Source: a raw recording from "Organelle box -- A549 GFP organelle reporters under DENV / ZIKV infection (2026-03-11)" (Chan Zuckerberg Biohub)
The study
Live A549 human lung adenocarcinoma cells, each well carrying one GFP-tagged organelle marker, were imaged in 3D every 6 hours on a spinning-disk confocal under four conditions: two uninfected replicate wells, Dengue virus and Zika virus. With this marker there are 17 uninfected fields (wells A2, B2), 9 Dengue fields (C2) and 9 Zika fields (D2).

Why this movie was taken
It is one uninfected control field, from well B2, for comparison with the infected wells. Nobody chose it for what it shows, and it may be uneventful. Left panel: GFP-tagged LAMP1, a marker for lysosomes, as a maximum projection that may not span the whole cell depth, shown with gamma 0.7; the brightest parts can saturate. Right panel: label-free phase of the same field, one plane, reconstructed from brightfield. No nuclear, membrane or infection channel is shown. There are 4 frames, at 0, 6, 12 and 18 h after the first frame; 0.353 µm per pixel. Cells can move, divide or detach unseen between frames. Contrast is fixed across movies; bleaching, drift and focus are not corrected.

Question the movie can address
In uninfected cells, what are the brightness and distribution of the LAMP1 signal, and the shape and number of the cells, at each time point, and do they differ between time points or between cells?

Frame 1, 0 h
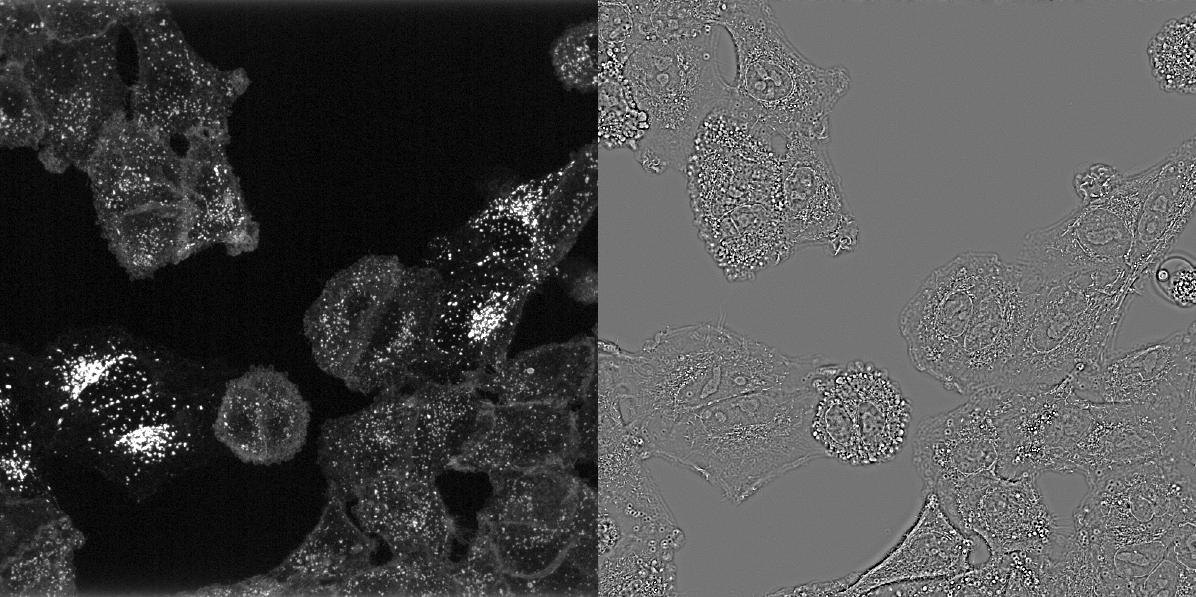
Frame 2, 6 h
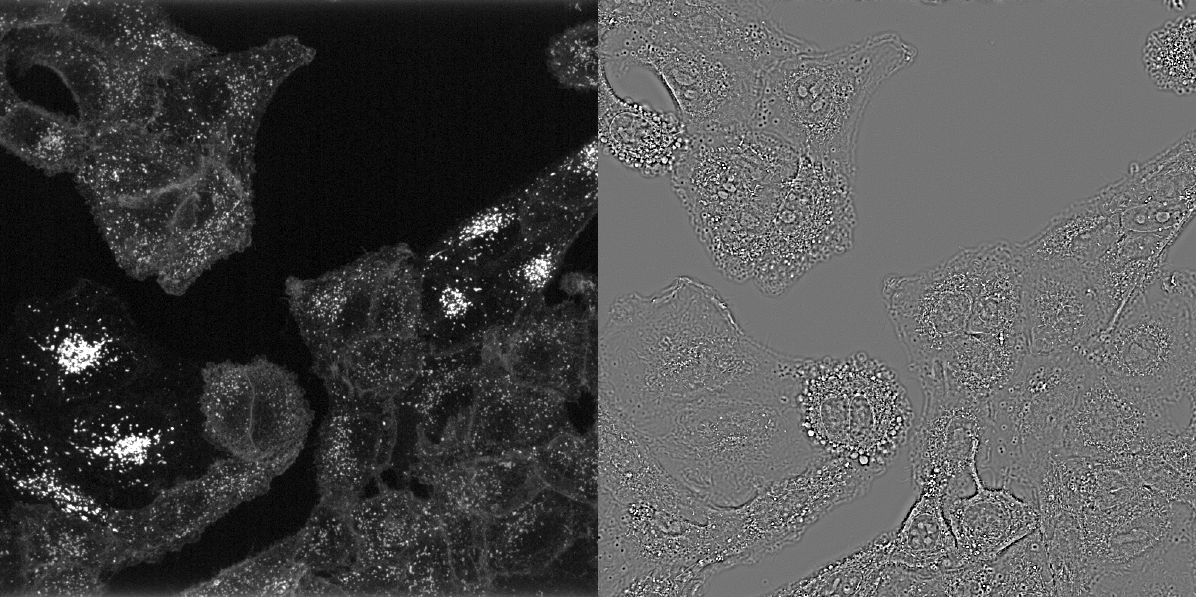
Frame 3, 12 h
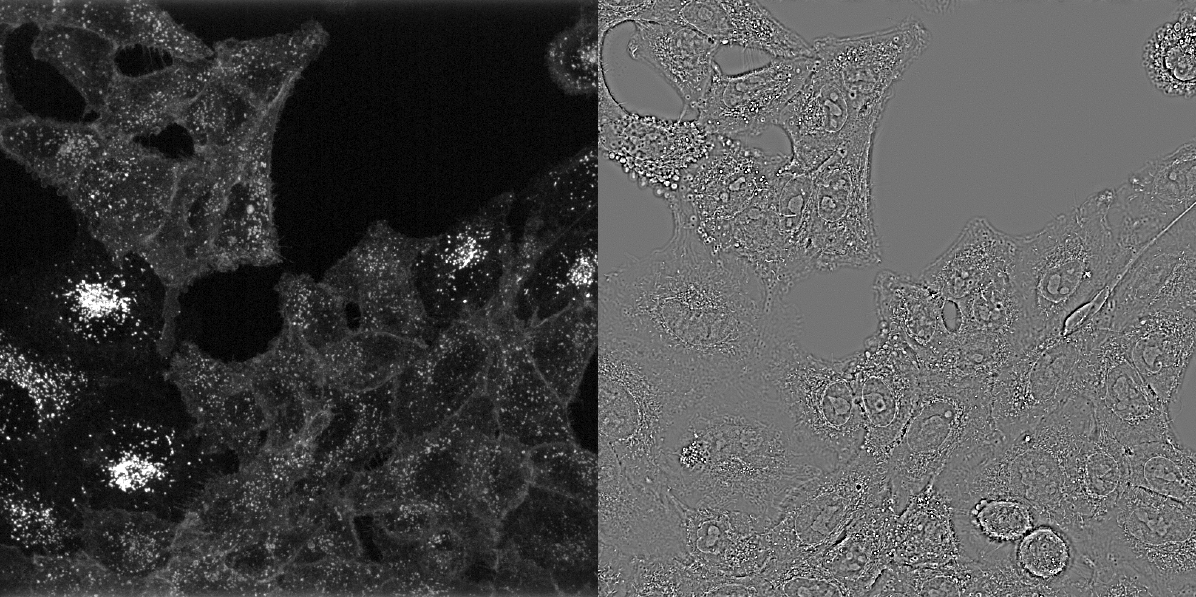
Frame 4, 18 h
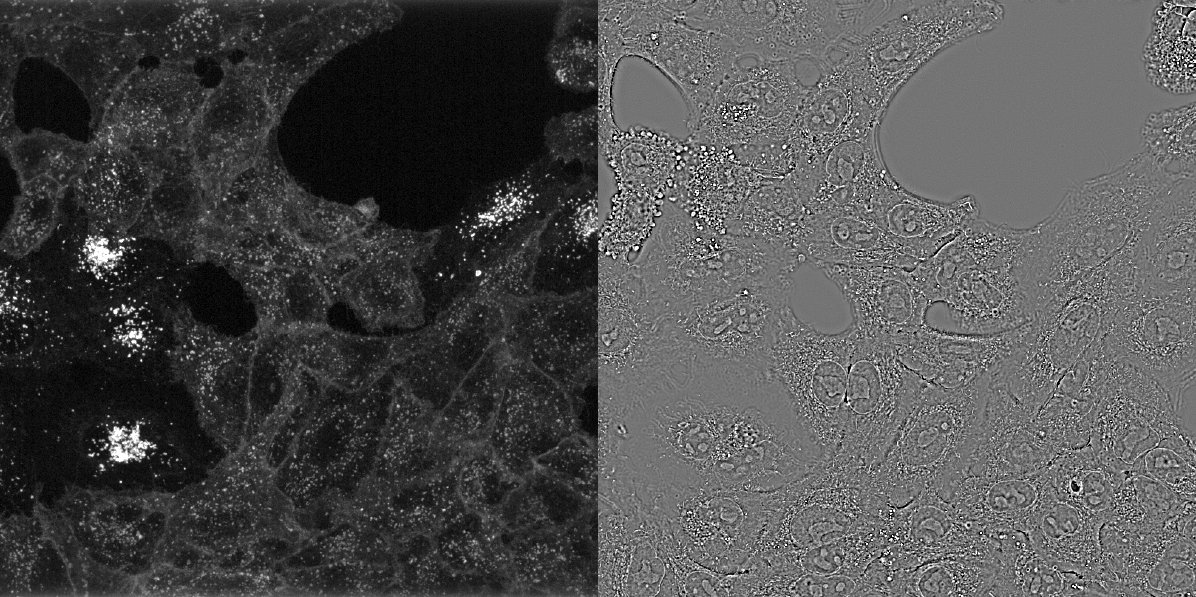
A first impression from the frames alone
Broad, flat cells pair intense perinuclear lysosomes with very little diffuse or border LAMP1. Seen: in all four frames a few cells hold saturated LAMP1 puncta in a perinuclear cluster and almost no diffuse signal, while most cells hold dim dispersed puncta plus haze and border signal. The bright pair is also unusually broad, flat and large-nucleated. Established: LAMP1 can reach lysosomes by way of the plasma membrane, and overexpression tends to raise surface LAMP1. Inference: higher expression alone should raise haze with puncta, so these cells may route LAMP1 more completely to lysosomes, retain it longer, or be a separate enlarged, polyploid or senescent-like state. A thin cell also gives less projected haze, so geometry could explain part of it.

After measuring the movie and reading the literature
Bright lysosomes with little haze in some cells
In one uninfected field about four or five human lung cancer cells carry intensely bright clustered lysosomes but usually less of the same marker spread over the rest of the cell than their neighbours; thinness can explain part of this, and the cause of the rest is untested.

The tests that would decide the cause could not be run: surface versus total LAMP1, unsaturated stacks with cell volume, DNA content, and a tag-free or second-colour control. What follows separates what is seen from what is inferred.

Seen. Most cells here carry dim scattered LAMP1 puncta over haze and bright borders. A broad pair and a second group, about 4-5 cells measured, hold intense perinuclear puncta with a dark remainder. After undoing gamma and subtracting background, the pair's haze is 2.4-4.7 units in 7 of 7 regions, below all 23 dim regions (8.0-18.6). The second group is less clean: 3.4-11.2, with 2 of 6 regions inside the dim range. Puncta are 13.4-30.3 in bright and 1.7-7.4 in dim regions. The haze/puncta ratio separates 13 of 13 from 23 of 23, although choosing cells for bright puncta builds in part of that gap. Mean signal overlaps between classes. Shared frames, and a hazy cell touching the pair, argue against illumination, bleaching or display as the cause; saturation understates the ratio gap.

Projection and shape matter. About 3 flat cells with ordinary puncta in another field have haze of 5.0-9.1. The maximum projection could lower apparent haze in thin cells through fewer noisy planes, smoother membranes or incomplete depth, so it could have produced much of the haze difference. It would not produce puncta at least 2.8-fold stronger than in those flat cells.

Results against a general rule: the extreme form appears in 0 of 5 other movies and a weaker one in 1 of 5. In other fields haze mostly rises with puncta, and bright blocks are hazier than their surroundings. One cell elsewhere has puncta like the pair's with full haze.

Large nuclei are not a shared feature: one or two near the pair look large or lobed, while one bright cell of the second group has an ordinary nucleus. Senescence is weakly supported; published senescent cells raise surface LAMP1, though haze is not a surface stain.

Inferred. I favour, at about 0.5, cell spreading plus a lasting difference in reporter expression or lysosome content. Kinship was not seen. Autofluorescent lysosomes (0.15) and more complete routing (0.12) remain open.

The record reports nothing on this and has no paper. The nearest paper opened, PMC13193097, shows that Arl8b loss shifts LAMP1 to the surface. What is left as new is a few untreated A549 cells combining clustered bright puncta with low haze: a new case of known heterogeneity, with an untested cause.

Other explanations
1. More complete routing to lysosomes or less surface recycling. For: pair haze below all 23 dim regions and slightly below flat cells; PMC13193097 shows the balance is regulated. Against: needs surface/total stain and volume, neither available; 2 of 13 bright regions overlap dim haze; thinness confounds. About 0.12. 
2. Low-reporter cells with autofluorescent lysosomes. For: perinuclear granules, broad cells, very low haze; green autofluorescence marks senescent cells (PMC9406876). Against: puncta exceed ordinary LAMP1-GFP puncta; second group retains haze. Needs a tag-free control or second colour; neither shown. About 0.15. 
3. Polyploid or senescent state as cause. For: breadth, one or two large or lobed nuclei. Against: one bright cell with an ordinary nucleus; about 3 flat cells without bright puncta; PMC12419843 finds surface LAMP1 raised in senescence. DNA content and SA-beta-gal not available. About 0.08. 
4. Geometry or projection alone. For: flat cells have low haze; haze tracks phase texture (rho 0.51-0.62 in this field). Against: puncta at least 2.8-fold stronger than in flat cells. About 0.08. 
5. Contaminating line: not testable, about 0.02.

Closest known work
Nearest opened: PMC13193097 (passages): new LAMP1 travels via the plasma membrane, and Arl8b loss raises surface LAMP1. Same: surface versus lysosome balance can shift. Different: knockdowns in HeLa and other lines. Left as new: only the co-occurrence of bright clustered puncta and low haze in about 4-5 untreated A549 cells. 
PMC12419843 (opened, passages): senescent cells raise surface LAMP1. Different: less haze here, although haze is not a surface stain. 
PMC6199859 (opened, passages): staurosporine gives flat, giant polyploid A549 cells. Different: drug-induced; no LAMP1 measure in the passages read. 
PMC9406876 (opened, passages): green autofluorescence marks senescent cells, attributed partly to lysosomes and lipofuscin. Supports rival 2; A549 not found in passages returned. 
Not opened, abstracts only: PMC9577959 (senescent lysosomal mass), PMC10990177 (lysosome heterogeneity), PMC13328634 (cell-to-cell enzyme variability).

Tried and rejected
First polygon script failed on panel width; repeated as a check. Block correlations mix cells, and bright blocks include cluster blur. Distance profiles include neighbours farther out. Regions were drawn by hand by one observer, not blind. No automated segmentation, thickness, volume, DNA content, surface stain or autofluorescence control could be had. Cells at the left edge with bright puncta were not included in the 13 regions. Only 3 of 16 other uninfected fields were checked. Searches on heterogeneity and LAMP1-GFP surface expression found no direct precedent.

